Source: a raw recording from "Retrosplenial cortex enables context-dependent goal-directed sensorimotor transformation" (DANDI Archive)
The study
Thirsty head-fixed mice learn to lick for water within 1 s of a 3 ms single-whisker deflection, but only in one of two background noises, alternating every 20 trials; licking after a 10 ms tone is always rewarded. The authors ask how context changes cortical activity flow from sensation to movement.

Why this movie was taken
One of many sessions with calcium indicators or calcium-insensitive controls, not selected for its content. Awake male PB178 (C57BL/6, P99), jRGECO1a (line inferred): brighter means more neuronal population calcium, though blood volume also alters brightness. Single panel: left dorsal cortex through the skull, widefield dF/F, anterior right, lateral up, midline at bottom; top right is outside the brain. Each frame averages 15 raw frames (0.15 s); 200 frames, 0-29.85 s; 27.8 µm pixels. Each pixel's 25th percentile is subtracted; black -3.8%, white +12.0%; no haemodynamic, motion or bleaching correction here. Pink noise (whisker unrewarded): 2.9 s whisker deflection, no lick response; 14.1 s no-stimulus trial, no lick response; 23.1 s tone, first lick about 23.8 s, water. Other movements are unlisted. Approximate positions (x,y %): whisker S1 (36,42), auditory (26,18), tongue/jaw M1 (74,52), whisker M1/M2 (70,81), retrosplenial (43,90).

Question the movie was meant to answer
Does cortical fluorescence change around the whisker, no-stimulus and tone trials in this context, and if so where and when?

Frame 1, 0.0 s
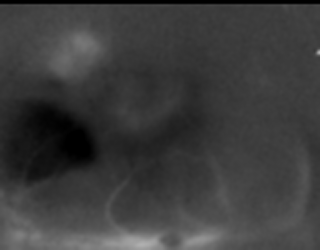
The movie shows the left dorsal cortex of a thirsty, awake mouse, where excitatory populations (the likely jRGECO1a-expressing cells, as the line is only inferred) report summed calcium from their spiking and from depolarised dendrites and axons. In other work, a whisker deflection reaches whisker S1 through the brainstem and thalamus within tens of milliseconds, then spreads to whisker motor cortex, while licking engages tongue/jaw motor cortex. Here, pink noise signals that whisker touch goes unrewarded, so the test is whether that flow still occurs, and how it compares with a tone that always pays.

No trial stimulus has arrived yet, but the cortex is not uniformly quiet. A patch at the auditory position stands above its own low baseline, perhaps driven by the continuous noise or by spontaneous activity. A posterior region medial to it, probably visual cortex, lies well below baseline, suggesting a momentary lull in population activity, though greater blood absorption could also darken it. Whisker S1 and tongue/jaw motor cortex show no strong focal activation. The strip along the midline near retrosplenial cortex is raised, but with vessels outlined nearby, blood volume or brain motion may contribute to it.

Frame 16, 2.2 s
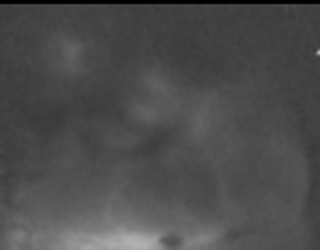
Before any trial stimulus, the cortex moves through spontaneous states, with neighbouring areas rising and falling on their own timescales. The probable visual cortex is still low at 0.3 s but back near its surroundings by 0.6-0.8 s. So fast a recovery, within a boundary resembling that of a cortical area, favours the end of a synchronous neuronal lull over a blood-volume change, which usually unfolds more slowly.

The auditory patch weakens until about 1.1 s, then only partly rebounds although the noise presumably continues, so constant sound drive alone does not explain its earlier level. Somatosensory populations switch fastest. Small patches near whisker S1 and in probable orofacial S1 at 0.8 s give way by 1.1 s to a broad trough over orofacial and neighbouring S1, a fall of about 4% within 0.3 s, and modest patches return by 2.2 s. Unlisted whisking or facial movement could drive them, as could internal activity. Retrosplenial and adjacent medial cortex rises more gradually and broadly, perhaps with arousal, though blood volume may contribute. The coming whisker response must therefore be judged against this changing baseline.

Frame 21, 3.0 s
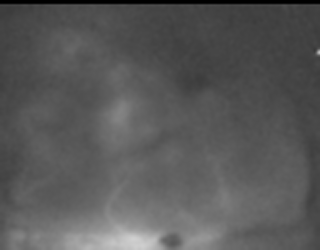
Whisker S1 now responds to the single-whisker deflection, although pink noise makes that touch unrewarded. A compact focus appears at the whisker S1 position at 3.0 s, absent at 2.9 s, rising about 3% and matching the deflection in place and time. Thalamic input probably drives this local population, with recurrent excitation amplifying it. An onset within one 0.15 s frame is too fast for a typical blood-volume rise, though a single frame cannot exclude spontaneous activity.

The patches just anterior, probably other somatosensory populations, were active from 2.5 to 2.9 s and fade as this focus appears, so the response is not simply their continuation. Auditory cortex hardly changes and stands out less only because its surroundings rise. A small spot in probable orofacial S1 dips slightly; in a delayed-licking task, whisker touch transiently suppresses orofacial cortex (PMC8285666), but a dip this small could be chance.

Medial and frontal cortex, including retrosplenial cortex and whisker M1/M2, brightens by about 2% in the same frame. This could be rapid spread from S1, but the rise is broad, so arousal, movement or a brain-wide fluctuation may contribute. Tongue/jaw M1 shows no distinct focus, consistent with no lick response.

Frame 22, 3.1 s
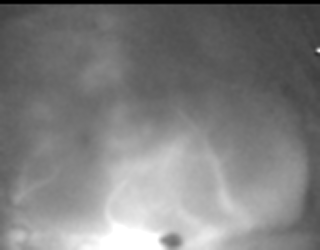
Activity now spreads far beyond the whisker S1 focus into a much larger medial network. Within one frame, a broad region between whisker S1 and the midline, probably trunk and limb S1 with adjacent motor and parietal cortex, rises by about 6% up to an oblique lateral border. Retrosplenial cortex reaches the top of the display range, and the frontal rim and whisker M1/M2 region rise too.

Such a rapid, area-bounded rise suggests recruited neuronal populations. Because it dwarfs the S1 response and favours probable body areas, I suspect a startle, postural adjustment or arousal, perhaps triggered by the touch, rather than simple S1-to-M1 relay. The vessels also stand out more, so brain motion or blood volume may add to the signal, most plausibly along the midline and frontal rim.

Whisker S1 does not fall: its signal edges up, but it no longer stands out because its surroundings have risen. A patch appears between it and auditory cortex, probably whisker S2, which in other work responds almost as early as S1 (PMC8285666). Tongue/jaw M1 rises only briefly, remains dimmer than medial cortex and has no focus, so this widespread activation shows no sign of specifically engaging the licking area.

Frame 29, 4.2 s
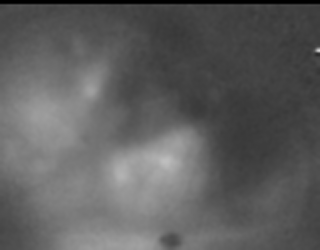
The cortical response narrows from the broad medial network to probable limb and trunk S1, which stays near its maximum from 3.45 to 3.75 s, then subsides. At 3.75 s the whole cortex rises again for one frame, and probable visual cortex nearly doubles its signal, reaching about 7% by 3.9 s. Such a shared step suggests renewed arousal or movement, though vessels also sharpen slightly.

By 3.9 s the strongest limb/trunk activity has shifted anterolaterally, perhaps from hindlimb/trunk toward forelimb populations, and by 4.2 s two foci remain in a territory at about half its peak. This sequence fits sensory feedback from a movement or posture change, though none was recorded. Thy1-jRGECO1a in cells halves in under 0.2 s (PMC6181368), so if this is such a line, the plateau needs continued firing rather than slow indicator decay.

Vessel outlines and most of the frontal flare are gone by 3.3 s, so brief brain motion probably contributed to those at 3.1 s, but retrosplenial signal stays high until 3.75 s and fades with limb/trunk S1. The probable whisker S2 patch strengthens by 3.3-3.5 s and outlasts the S1 focus, perhaps through sustained recurrent activity or self-generated whisking. Whisker M1/M2 declines, with a brief rebound at 3.75 s, and tongue/jaw M1 stays low, so activity does not visibly progress to the licking area.

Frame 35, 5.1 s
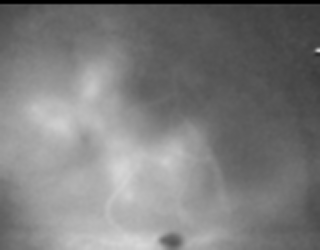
The cortex enters a second, slower activation that is broad but strongest at whisker S1. From about 4.5 s, probable visual, parietal and retrosplenial cortex and the probable S2 patch brighten together, filling the gap behind the somatosensory foci. By 5.1 s a sharper focus stands out laterally in probable visual cortex. Renewed arousal or movement could drive this, but nothing was listed. The broad rise takes hundreds of milliseconds, and vessel outlines emerge from 4.7-4.8 s, so blood volume or brain motion may contribute.

At 5.0 s a small focus appears at the whisker S1 position, rising about 2.5% in one frame while the cortex around it falls slightly, then blurring by 5.1 s. With no new deflection, self-generated whisking or spontaneous activity is likely. Its step is close in size to the one that followed the deflection, so a brief whisker S1 focus does not by itself mark a touch.

The limb/trunk foci persist; the posterior one extends medially by 4.5 s, suggesting that neighbouring body populations join in. Tongue/jaw M1 rises only slightly and diffusely.

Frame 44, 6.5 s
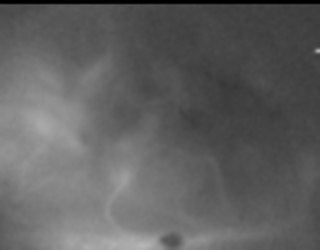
Limb and trunk S1 now undergoes a second strong recruitment, then shuts down. Its separate foci strengthen at 5.4 s and merge by 5.7 s into one block with a sharp oblique lateral border, reaching about 10% in a territory close to the one active after the deflection. So the activation that began broadly becomes a body-area event. Recurrence without a listed stimulus favours a body movement or posture change feeding back to these populations, and makes the earlier surge less specific to touch.

About a third of this signal is lost by 6.0 s and two-thirds by 6.5 s, probably as firing stops and indicator calcium decays, leaving one small focus beside a vessel. Probable visual cortex broadens, peaks at 5.4 s and declines more slowly, while whisker S1 fades steadily and the possible S2 patch narrows to a faint oblique streak.

Vessel outlines outlast the activity, and lateral and frontal cortex darkens by 6.5 s, so delayed blood-volume increase may deepen the decline. Tongue/jaw M1 shows no focus.

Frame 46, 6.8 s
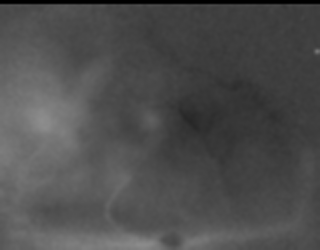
Dorsal cortex keeps settling into a low-activity state, with no listed event to explain the timing. The remaining limb/trunk population falls silent: its small focus weakens at 6.6 s and is nearly gone by 6.8 s, while the adjoining vessel stays visible. That separation suggests the focus was mainly neuronal calcium and the vessel line a blood or motion signal. Retrosplenial and neighbouring medial visual cortex drops too, mostly after 6.6 s, perhaps as shared arousal-related drive is withdrawn.

Lateral probable visual cortex also dims but holds a focus, so its population disengages later than the body areas. The possible S2 streak keeps fading. A faint spot emerges anterior to whisker S1, probably in anterior barrel or nose S1 because it lies more lateral than the limb territory, but it is barely above its darkening surroundings.

Sensorimotor cortex anterior to it darkens further, and a previously bright vessel there turns dark, so increased blood absorption may deepen the apparent lull. Tongue/jaw M1 remains low.

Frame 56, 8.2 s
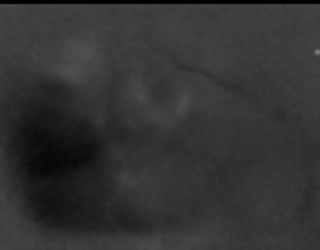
Probable visual cortex re-engages after 6.9 s, then falls abruptly far below baseline. Its focus elongates by 7.0 s and peaks at 7.5 s near 7%, alongside broader activity reaching retrosplenial cortex. A shared arousal or visual drive is possible, but nothing was listed.

The signal is weaker by 7.8 s, yet the steep collapse comes only between 8.0 and 8.2 s, from about +4% to -3%. Its speed and confinement to a posterior territory like that at 0.3 s favour synchronous neuronal silence, probably lost drive or active inhibition, over blood absorption alone. Thy1-jRGECO1a in cells halves within 0.2 s (PMC6181368), so such an indicator could follow a fall this fast. These populations then probably had tonic calcium to lose.

Auditory cortex activates too, peaking at 4-5% at 7.7 s and largely fading by 8.2 s; without a listed tone, this is probably spontaneous. A faint curved band emerges in somatosensory cortex near and anterior to whisker S1 as the posterior areas fall, so the silence is not cortex-wide. One dark frontal vessel fades while another persists, so absorption there has eased only partly. Tongue/jaw M1 stays low.

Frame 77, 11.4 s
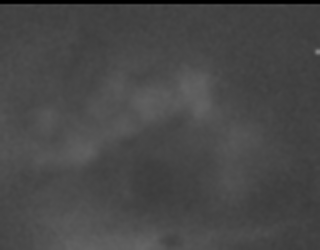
Probable visual cortex falls deeper into silence, then recovers in under a second. Its core passes below the display floor by 8.4 s and, after a brief partial lift at 8.6 s, stays there until 9.6 s. Medial areas follow intermittently, dropping with it at 8.7 s and 9.2 s but lifting by 9.3 s, leaving a wedge with a straight medial edge, probably V1. By 9.9 s only a strip along that edge is strongly low, and by 10.4 s the area nearly matches its surroundings. This uneven recovery within area-like borders favours populations losing and regaining drive at different times, although blood-volume increase after the 7.5 s activity could deepen the trough. Auditory foci flicker weakly at 8.7-8.9 s.

As visual cortex recovers, anterolateral S1, probably orofacial, and a patch near whisker S1 activate by 10.4 s. At 11.1 s whisker S1 flares to about 3% together with probable visual cortex, while orofacial S1 dips below baseline. By 11.4 s this gives way to a weak band joining S1 to visual cortex, while limb/trunk S1 stays low. Unlisted whisking or facial movement is plausible. Retrosplenial cortex also rises, and tongue/jaw M1 lifts faintly as part of a diffuse frontal band, without evidence of licking.

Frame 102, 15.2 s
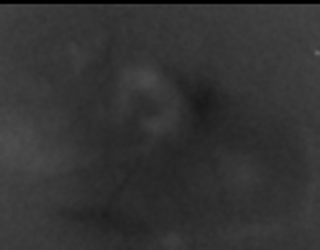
Spontaneous activity continues through the no-stimulus trial, with somatosensory populations switching between active and silent states. Probable orofacial S1 peaks near 4% at 11.6 s. By 12.0 s S1 activity concentrates anterior to the whisker position, while a broad frontal motor patch rises; it reaches tongue/jaw M1 but centres anteromedially, and largely fades by 13.2 s without a listed lick. Auditory cortex falls low as probable visual cortex brightens at 12.6 s. The thin arc travelling along the frontal rim is probably optical, not a cortical wave.

S1 then falls below baseline at 13.4 s, and by 13.5 s auditory, visual, retrosplenial and limb areas are low too. Within about 0.3-0.5 s whisker and neighbouring S1, probably anterior barrel and orofacial, re-form a broad active block that is present by 14.0 s, so the trial marker did not cause it. At 14.6 s a compact part of that block falls silent while visual cortex stays active, and it recovers by 14.7 s. By 15.2 s a wider decline leaves the anterior populations lowest. This favours local withdrawal of drive or inhibition, although dark vessels suggest blood absorption deepens the wider decline, including retrosplenial cortex. Without any stimulus, these swings set the background for judging trial responses.

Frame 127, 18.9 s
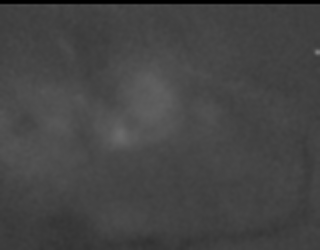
Somatosensory populations keep exchanging activity without a listed stimulus. Those anterior to whisker S1, which were deeply low at 15.2 s, are active by 15.8 s as the whole cortex lifts, so their silence was brief. Activity then concentrates at and just anterior to whisker S1, reaching about 4-5% locally between 16.1 and 16.7 s, and breaks into weaker foci by 17.1 s, one at the whisker position and another probably in orofacial S1. Self-generated facial movement could drive this, as could recurrent cortical dynamics.

By 17.7 s the S1 core falls silent while limb/trunk S1 and auditory cortex activate around it. This opposition favours redistributed neuronal drive or inhibition over a shared blood-volume change. The curved auditory band, with no tone listed, shows that auditory activation alone does not mark a cue.

Both surrounding areas fade by 18.3 s. Lateral probable visual cortex then flares to about 4-5% at 18.6-18.8 s and largely fades by 18.9 s, while S1 re-engages as a rounded block with a small focus posteromedial to the whisker position. Nothing listed explains this visual burst. Tongue/jaw M1 shows no focus, and retrosplenial cortex ends near the cortex-wide level.

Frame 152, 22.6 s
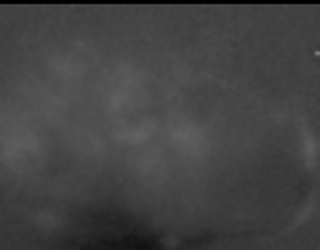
Somatosensory populations cycle between activity and silence in the seconds before the tone. At 19.5 s a probable orofacial S1 patch is low while the patch posteromedial to whisker S1 and ring-like probable visual cortex are active. By 19.7 s a sharply bounded oval just anterior to the whisker focus has fallen about 2% below baseline, with visual cortex still active beside it. The oval shrinks by 20.1 s as orofacial S1 switches on, and is largely gone by 20.4 s. Such adjacent reversals favour local shifts in drive and inhibition over shared blood volume.

Tongue/jaw M1 shows a faint patch at 20.1 s alongside orofacial S1, gone by 20.7 s. Coupled S1-M1 activity or a small jaw movement could explain it, but no lick was listed, so activity here alone does not mark licking.

After a strong S1 patch medial to the whisker position at 20.7 s, activity moves to limb/trunk S1 by 21.5 s amid a broad decline. At 21.8 s auditory cortex jumps about 3% in one frame, with probable orofacial S1, as the whole cortex lifts. S1 near the whisker position stands out again by 22.1 s, and the auditory foci weaken by 22.6 s, before any tone. Retrosplenial cortex ends very low; its overlap with midline vessels makes increased blood absorption plausible.

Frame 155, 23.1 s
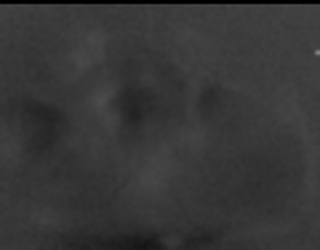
Two sensory territories fall abruptly into low activity just before the tone, then begin to recover as it arrives. Probable lateral visual cortex drops first, by 22.8 s. Somatosensory populations at and just anterior to the whisker S1 position follow by 22.9 s, as the active patches there vanish. Each compact drop develops within about one 0.15 s frame, favouring withdrawn drive or synchronous inhibition over blood absorption. Both precede the tone frame, so they are probably spontaneous.

At 23.1 s both troughs are shallower, and a faint patch rises at the auditory position. The auditory signal seen slightly more posteromedially until 22.8 s had faded by 22.9 s, so this may be the start of a tone response, but it is weak and coincides with recovery elsewhere. A small focus also appears just posterior to the S1 trough. Probable orofacial S1 stays locally low, and tongue/jaw M1 shows no focus, so no lick-related activation is evident yet.

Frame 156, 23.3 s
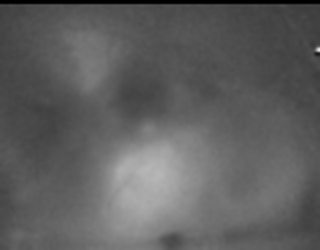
The tone now engages auditory cortex and, more strongly, a large medial sensorimotor territory, about half a second before the first listed lick. The faint auditory signal at 23.1 s becomes a clear, tapering patch within one frame, consistent with thalamic drive and local recurrent excitation, although similar patches have appeared without a tone.

Limb and trunk S1, probably with adjacent motor and parietal cortex, rises into a broad block much like the one after the whisker deflection. Its return after a different stimulus, and before licking, suggests a shared startle, postural or arousal response rather than a lick command; the unprompted 5.7 s event shows it can also occur spontaneously. Motion appears at the frontal edge, but is unlikely to create this smooth block.

Medial frontal cortex forms a weaker arc, possibly M2, and retrosplenial cortex largely leaves its low state. The trough at and anterior to whisker S1 persists relative to its surroundings, so recruitment is selective. Tongue/jaw M1 rises diffusely without a focus.

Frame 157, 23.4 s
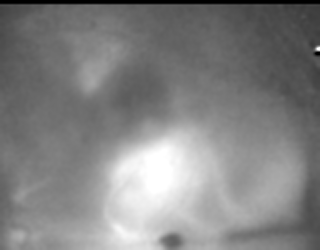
Limb and trunk S1, probably with adjacent motor cortex, escalates sharply after the tone, still about 0.4 s before the first listed lick. Within one frame the block brightens until its core passes the top of the display range, and its active territory extends anterolaterally, probably into forelimb populations. Recurrent excitation and feedback from a startle or body adjustment could build this signal, while indicator calcium accumulates from ongoing spiking. Postural preparation for licking is also possible.

The medial frontal arc, possibly M2, strengthens too, but a dimmer gap separates it from S1, suggesting parallel recruitment rather than one spreading wave. Auditory activity persists and concentrates at its medial tip. The populations at and just anterior to whisker S1 lift slightly but remain a relative trough, so they share little of this drive.

Tongue/jaw M1 and the adjoining orofacial S1 have risen by about 5% in two frames and already exceed their brief level after the unrewarded touch. The rise is diffuse, without a separate focus, but it fits early engagement of licking circuits. Vessel outlines sharpen around the block and posteriorly, so brain motion probably adds to the widespread rise.

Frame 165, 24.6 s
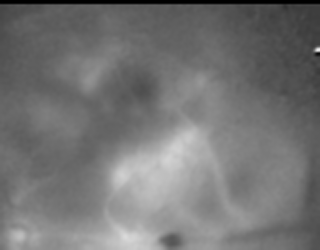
Licking circuits engage before the first listed lick, as activity extends anterolaterally from limb and trunk S1 into probable orofacial S1 and frontal motor cortex. Tongue/jaw S1 and M1 reach about nine-tenths of their later peak by 23.6 s, before the first lick at about 23.8 s. The limb/trunk block peaks in the same frame, so feedback from that lick cannot explain either rise. Motor preparation or early jaw and tongue movement before spout contact could drive the orofacial part, and a startle or postural change the limb part. By 23.9 s the limb/trunk block has weakened, while tongue/jaw cortex stays near its maximum until about 24.3 s.

A clearer patch in probable orofacial S1 stands out by 24.0-24.1 s, as expected if tongue, jaw and water contact now add sensory input. Tongue/jaw M1 still forms no separate focus, so command and feedback cannot be separated once licking starts. Limb/trunk S1 rebrightens at 24.3-24.5 s, mainly anterolaterally, as vessels and the midline also brighten, so lick-related motion probably contributes.

By 24.6 s most areas have dimmed but remain well above their pre-tone level. Auditory activity outlasts the 10 ms tone, perhaps through recurrent firing or licking sounds. The trough at and anterior to whisker S1 persists relative to its surroundings and sharpens anteriorly, so this recruitment remains selective.

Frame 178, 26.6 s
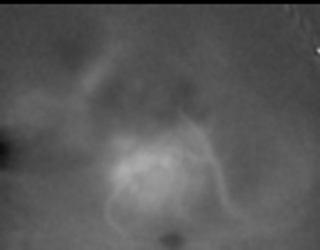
Limb and trunk S1 re-engages during the licking period. It strengthens sharply by 25.2 s, then condenses from an elongated block into a rounded core by 25.9 s, losing its anterolateral extension. Midline and frontal signals flare at 24.9-25.1 s but fall by 25.4 s while the core stays strong, so motion or cortex-wide arousal alone cannot explain it. Sustained limb or postural feedback is plausible, though no such movement was listed. The core declines by 26.3 s and is much weaker by 26.6 s.

Probable orofacial S1 loses its patch by 25.9 s and then turns low relative to its surroundings, while the diffuse frontal activity covering tongue/jaw M1 also fades, perhaps as licking slows. Delayed blood-volume increase may deepen this wide decline.

The lasting signal I called auditory narrows to an oblique streak between the auditory and whisker S1 positions, better matching the earlier possible S2. Auditory cortex itself is low by 26.6 s. Far posterior cortex, probably visual, darkens abruptly from about 26.4 s.

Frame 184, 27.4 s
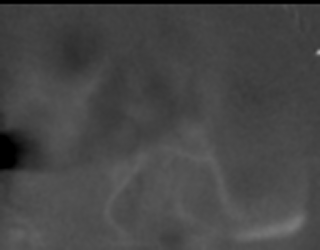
Limb and trunk S1 disengages as activity passes briefly to posterior cortex, then both subside. The limb/trunk core dims steadily from 26.6 s; by 27.0 s only a small posterolateral focus stands out, and by 27.3 s mostly vessel outlines remain. Meanwhile, a broad territory posterior to whisker S1, probably lateral visual and temporal association cortex, rises sharply by 26.9 s, holds until 27.0 s and is mostly gone by 27.4 s. Opposite changes in adjacent areas favour redistributed neuronal drive, perhaps linked to arousal.

The possible S2 streak merges with this territory's sharp anterior border, so its assignment to S2 is less secure. Whisker S1 populations are excluded: their trough deepens by 27.2 s, then eases patchily. Auditory cortex stays low, forming a compact trough, and tongue/jaw M1 remains dim and unfocused.

The far-posterior trough deepens while nearby cortex brightens. Local visual silence could explain this, but its fixed, straight medial edge makes an optical contribution possible, as with the frontal-rim arc.

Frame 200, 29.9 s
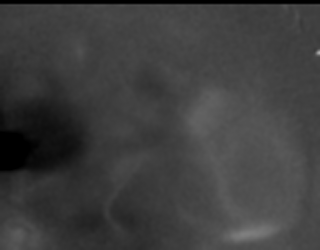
After the reward, visual and somatosensory populations return to rapid cycling between silence and activity, while frontal motor cortex engages more slowly. Probable visual cortex falls deeply from 27.9 s, is lowest at about 28.5 s, largely recovers by 29.0-29.1 s, then falls again by 29.9 s. Its trough expands and retracts along a curved anterior border, so an optical effect may explain only the straight-edged core I questioned earlier, which stays dark throughout. Two falls within about 2 s favour synchronous neuronal silence over blood volume.

Whisker S1 leaves its long trough: a focus just anterior at 28.7 s gives way to a streak at the whisker position by 29.1 s. Populations further anterior then fall silent at 29.4 s and partly recover by 29.9 s, with no listed stimulus.

From 28.2 s, frontal cortex including tongue/jaw M1 rises by 1-2% as a broad dome, strongest around 28.7-29.1 s and much weaker than during licking. A probable orofacial sensorimotor patch persists on its lateral edge. Unlisted late licking or facial movement is plausible, but M1 still lacks a separate focus. The tone-evoked limb/trunk response is gone, and retrosplenial cortex ends low.

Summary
In the left dorsal cortex of this awake mouse, spontaneous shifts of population activity continued throughout, with brief stimulus-associated responses on top. Touch and sound normally enter through thalamus and spread through cortical connections; jRGECO1a reports the summed calcium. During pink noise, a focus appeared at whisker S1 at 3.0 s, followed by a broad medial surge at 3.1 s that narrowed to probable limb/trunk S1 and stayed near maximum until 3.75 s. Without a listed stimulus, whisker S1 flared at 5.0 s and the limb/trunk territory activated again, peaking around 5.7 s. Probable visual cortex collapsed at 8.0-8.2 s and recovered by about 10.4 s. Somatosensory populations cycled between activity and silence, with a cortex-wide dip at 13.4-13.5 s, before the no-stimulus marker. The tone was followed by auditory and limb/trunk activity at 23.3 s. Limb/trunk S1 peaked at 23.6 s, when tongue/jaw S1 and M1 had nearly reached their maximum, before the first lick at about 23.8 s. Limb/trunk S1 re-engaged until about 26.3 s, and deep posterior troughs returned by 27.9-29.9 s.

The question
Partly. Fluorescence rose about 3% at the whisker S1 focus at 3.0 s and spread across medial cortex at 3.1-3.75 s, without a sustained tongue/jaw rise or lick. No change was clearly locked to the no-stimulus marker at 14.1 s: the S1 block was present at 14.0 s, and the later local silence resembles other spontaneous swings. After the tone, auditory cortex and limb/trunk S1 rose at 23.3-23.6 s. Tongue/jaw S1 and M1 rose diffusely over the same frames, starting about half a second before the first lick, and stayed high until about 24.3 s. This sustained orofacial rise is what most distinguishes the rewarded tone from the unrewarded touch, and a calcium-insensitive control mouse darkened there during licking. Each trial type occurs once, and some fluctuations were as large without a stimulus: auditory cortex jumped 3% in one frame at 21.8 s, like the tone step, and whisker S1 stepped almost as much at 5.0 s as after touch, though not at the same spot. Motion and blood volume were uncorrected, and there is no rewarded-whisker context, so causes and context effects remain unresolved.

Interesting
1. Probable limb/trunk S1 activated after touch, around 5.7 s, and after tone before licking; in a rewarded session of the same mouse it also followed all three whisker deflections. This could reflect a shared startle, postural or arousal state. Calcium-insensitive controls moved by only about 2% there, so I am confident of the recurrence and fairly confident it is mainly neuronal, but not of its cause. Body video, limb EMG and pupil tracking, aligned over many trials, would test it.

2. Populations at and just anterior to whisker S1 fell below baseline at 19.7 s and again by 22.9 s, before the tone. After the tone they rose but stayed low relative to their neighbours until about 27.4 s. Local inhibition or reduced whisking could exclude them from the wider recruitment; local blood absorption could contribute. My confidence is moderate. Whisker tracking, haemodynamic correction and interneuron recordings would help.

3. Probable visual cortex repeatedly fell far below baseline, at 0.0-0.3, 8.2-9.8, 27.9-28.7 and 29.9 s. This suggests synchronous silence of tonically active populations, like the local off-periods known from drowsy or low-arousal cortex (PMC4686423). Similar compact falls occurred in another session of this mouse, whereas the two calcium-insensitive controls viewed showed none so deep or fast, which favours a neuronal origin except for the straight-edged core at 27.4 s. Electrophysiology would decide; pupil and light monitoring could reveal triggers.

